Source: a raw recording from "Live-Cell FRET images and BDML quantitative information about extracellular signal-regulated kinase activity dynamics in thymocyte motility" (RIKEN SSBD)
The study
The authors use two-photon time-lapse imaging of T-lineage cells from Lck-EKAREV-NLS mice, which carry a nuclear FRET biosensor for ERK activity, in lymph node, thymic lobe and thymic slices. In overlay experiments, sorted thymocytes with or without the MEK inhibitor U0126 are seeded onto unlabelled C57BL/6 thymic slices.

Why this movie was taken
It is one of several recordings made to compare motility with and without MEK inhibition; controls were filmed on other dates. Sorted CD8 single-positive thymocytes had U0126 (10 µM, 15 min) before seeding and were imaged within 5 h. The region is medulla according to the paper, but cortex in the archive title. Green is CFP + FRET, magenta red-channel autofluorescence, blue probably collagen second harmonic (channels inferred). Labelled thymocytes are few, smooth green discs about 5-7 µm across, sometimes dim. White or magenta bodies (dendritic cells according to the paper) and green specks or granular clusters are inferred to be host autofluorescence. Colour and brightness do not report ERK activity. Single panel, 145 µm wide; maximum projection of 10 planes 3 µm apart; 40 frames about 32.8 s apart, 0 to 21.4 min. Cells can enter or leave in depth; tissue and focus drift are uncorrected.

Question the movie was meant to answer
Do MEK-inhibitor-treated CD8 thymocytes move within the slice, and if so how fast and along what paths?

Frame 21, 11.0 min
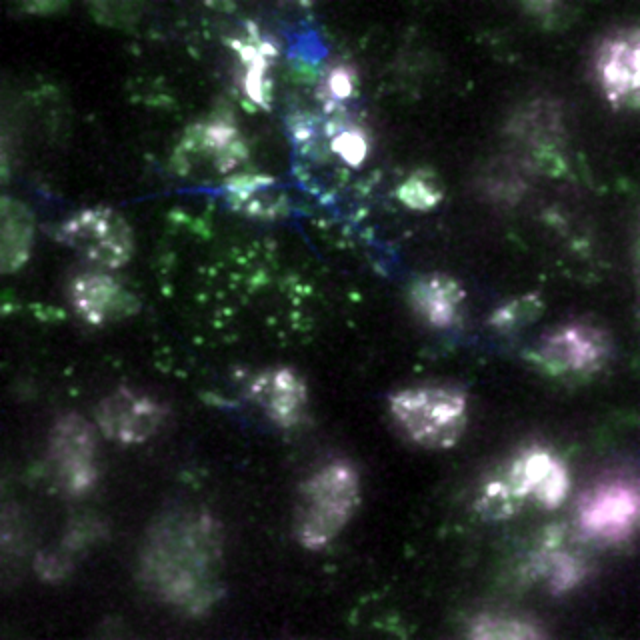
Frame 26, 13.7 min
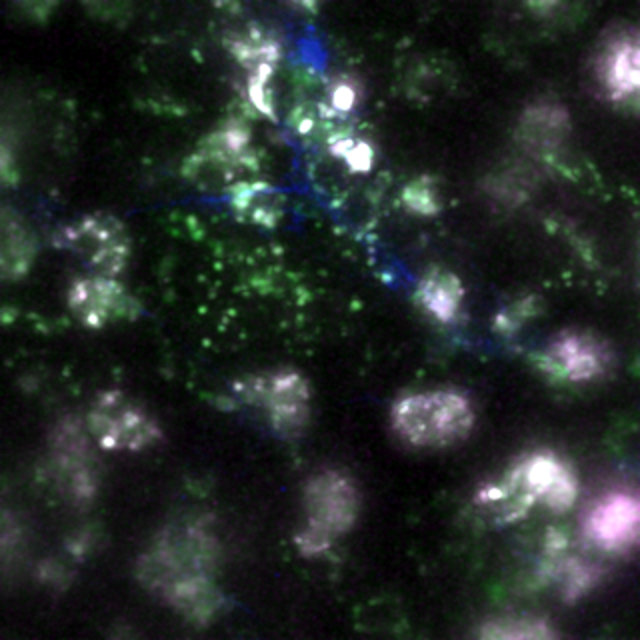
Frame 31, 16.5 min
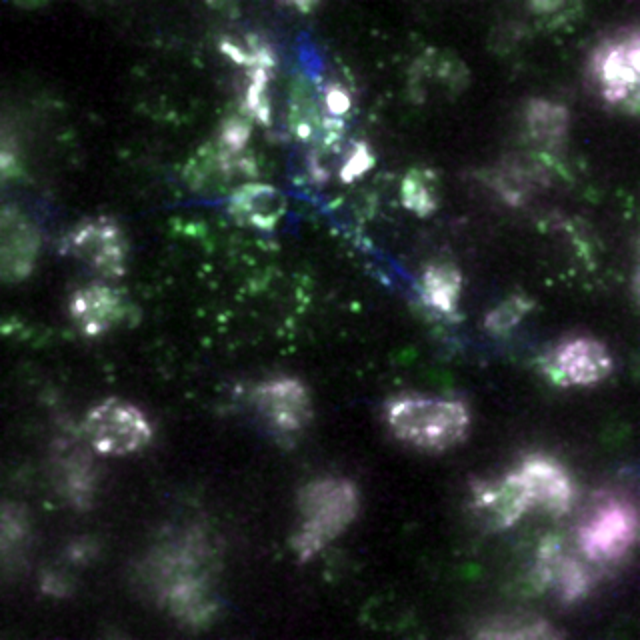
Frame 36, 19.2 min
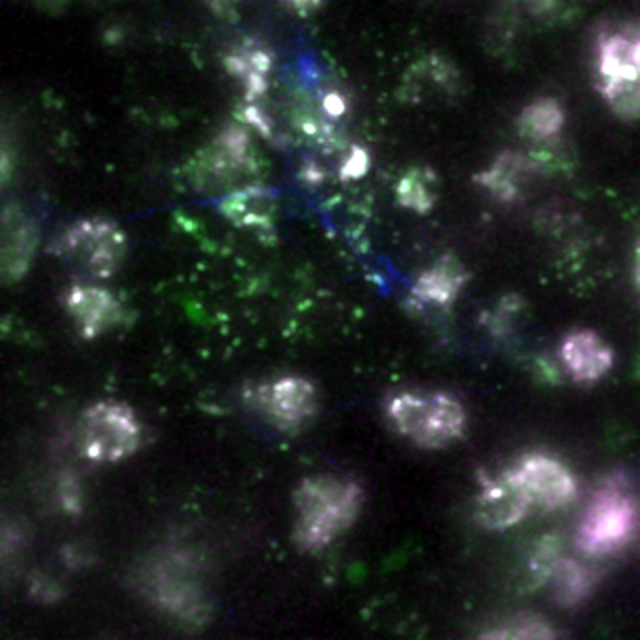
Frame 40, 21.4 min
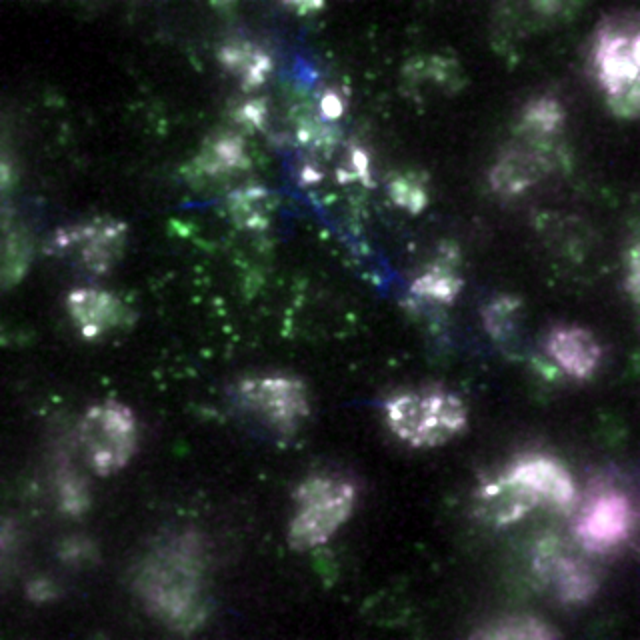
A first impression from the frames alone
Straight path with alternating long and short steps: the longest track in the movie. A dim thymocyte nucleus near the arm-bearing host cell from 14.3 min can plausibly be linked through to 21.4 min, a net shift of about 40 µm with almost no sideways deviation. It creeps at first. Between 16.5 and 19.8 min its steps then alternate, very roughly 11, 1, 9, 2, 4 and 0 µm per 33 s interval, while host bodies barely move. Direction survives each stop, so polarity seems to be kept while propulsion switches off and on. This could reflect bursts of actomyosin contraction, a nucleus repeatedly caught and released at narrow gaps while the cell body moves steadily, or stepwise contacts. It differs from a stop that resets direction. There are too few steps to claim a rhythm, and no control shows whether MEK inhibition matters.

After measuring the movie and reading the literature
One treated T cell advances in uneven steps
One young killer T cell pretreated with a MEK blocker moved about 40 µm through a thymus slice in uneven steps with a roughly kept heading, which fits ordinary stop-and-go T-cell movement, and its long-short alternation is no more than chance would give.

The claimed pattern fails its main test. In one cell, six steps in frames 31-37 run long, short, long, short, long, short, but random order alternates fully 17% of the time, and a run as long as the one in the whole track (8 of 14 steps) appears in 22% of shuffles. Two other cells in the movie alternate by chance for 5 steps as well. The comparison with controls and the 3D tracking that the claim also needs could not be made.

The track itself is real. A CD8 thymocyte nucleus pretreated with a MEK inhibitor can be fitted in 15 of 15 frames from 13.7 to 21.4 min, moving 39.8 µm along a 47.7 µm path. The steps in question are 11.2, 2.8, 7.7, 1.7, 4.7 and 1.0 µm. Nearby host bodies move at most 0.7 µm per frame, so the long steps are not drift, though the shortest is close to the error. The path is not straight from the start: the cell creeps upward, turns 108 degrees, and only then runs with straightness 0.93. After that its heading changes by only 26-27 degrees across 3 of 3 slow spells. Only 1 of the 3 short steps in the alternating stretch is an arrest by a published 2 µm/min limit. A second, dimmer cell passes about 9 µm away at frame 36; an identity swap is unlikely.

Could the projection have produced it? Simulated cells at constant 3D speed, with or without scan delays, gave such uneven and straight tracks in at most 0.05% of runs. The models are simple, and depth motion may have shortened single steps; raw stacks would decide.

The best description is ordinary stop-and-go T-cell migration. Turning was larger around small steps, as known for T cells, though position error adds to this. The cause is untested. A more elongated nucleus tended to precede a longer step (rho 0.45, p = 0.11); this leans toward nuclear hold-up, known from tumour cells, but blur during the stack would look the same. Another cell was similarly uneven, and a third was steady.

The nearest paper I opened, PMC5747518, describes spontaneous pauses in T cells with calcium signals. What is left as new is one more cell, of another subset and tissue. The source paper reports average speeds and random changes of direction; the passages read contain no step analysis. None of the three other movies gave a usable track, so nothing can be said about MEK inhibition.

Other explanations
1. Steady 3D speed, short steps being movement in depth plus z-scan timing: about 5% as whole cause. For: the data are projections; frames 30 and 33 are smeared. Against: simulated constant 3D speed in a 27 µm slab, with or without scan delays, reached the observed CV with straightness >=0.9 in at most 0.05% of runs; the in-plane steady model never reached the CV. Limits: 7.5 µm per frame and turning noise were assumed, threshold chosen after seeing the track. Disc brightness did not follow step length (p = 0.56, 0.72), but projected brightness is a weak depth cue. A cell with varying speed AND depth motion is not excluded. The deciding test, the raw z-stack, could not be run.
2. Wrong link: about 10% for at least one, likeliest at frames 25-27 (dim) or 36-37. It would not explain steps 31-36.
3. Nuclear hold-up and release: about 12% as main cause. For: nuclear recoil produces speed peaks in fibrosarcoma cells, and here a more elongated nucleus tended to come before a longer step (rho 0.45, p = 0.11; 0.50, p = 0.14 from frame 30), not significant but in this rival's direction. Against: elongation may be motion blur during the stack. Untested: needs a membrane label and faster imaging.
4. Rhythmic propulsion pulses: about 3%. Against: shuffle tests; two-frame alternation is at the sampling limit.
5. Drift: excluded for the long steps.
Several may act together.

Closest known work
PMC5747518 (opened by keyword), the nearest: same - T cells show stop-and-go motility with spontaneous pauses that coincide with calcium signals; Orai1 block lowers pausing and straightens paths. Differs - human T cells and mouse CD4 T cells, lymph node and microchannels, no MEK inhibitor. Left as new: only that one MEKi CD8 thymocyte in a thymic slice looks similar.
PMC7237209 (opened): same - T cells go straighter during faster steps. Differs - zebrafish, population statistics.
PMC5647329 (opened): same - switching between fast straight and slow confined motion, ROCK-dependent. Differs - effector CD8 cells, inflamed lung.
PMC6627020 (opened): same - speed oscillation with nuclear deformation and recoil. Differs - fibrosarcoma cells in collagen and devices.
PMC6277225 (source, opened): same cells and treatment; average speed.
PMC10672806 (not opened, search listing only): T-cell motion across mouse tissues.

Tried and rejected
Fitting the plain green channel failed for frames 26-29 (host glow broadened the fit), so green excess over red and blue was used. Automatic detection in the other movies gave no usable track. Brightness against step length: no relation. Elongation against next step: weak positive, not significant. Literature searches for periodic speed pulsing and medullary thymocyte pauses gave no closer match. Drift, depth motion at steady speed and scan timing do not produce the pattern alone in the tests made. Not possible: 3D tracking in raw stacks, comparison with control tracks, membrane label.

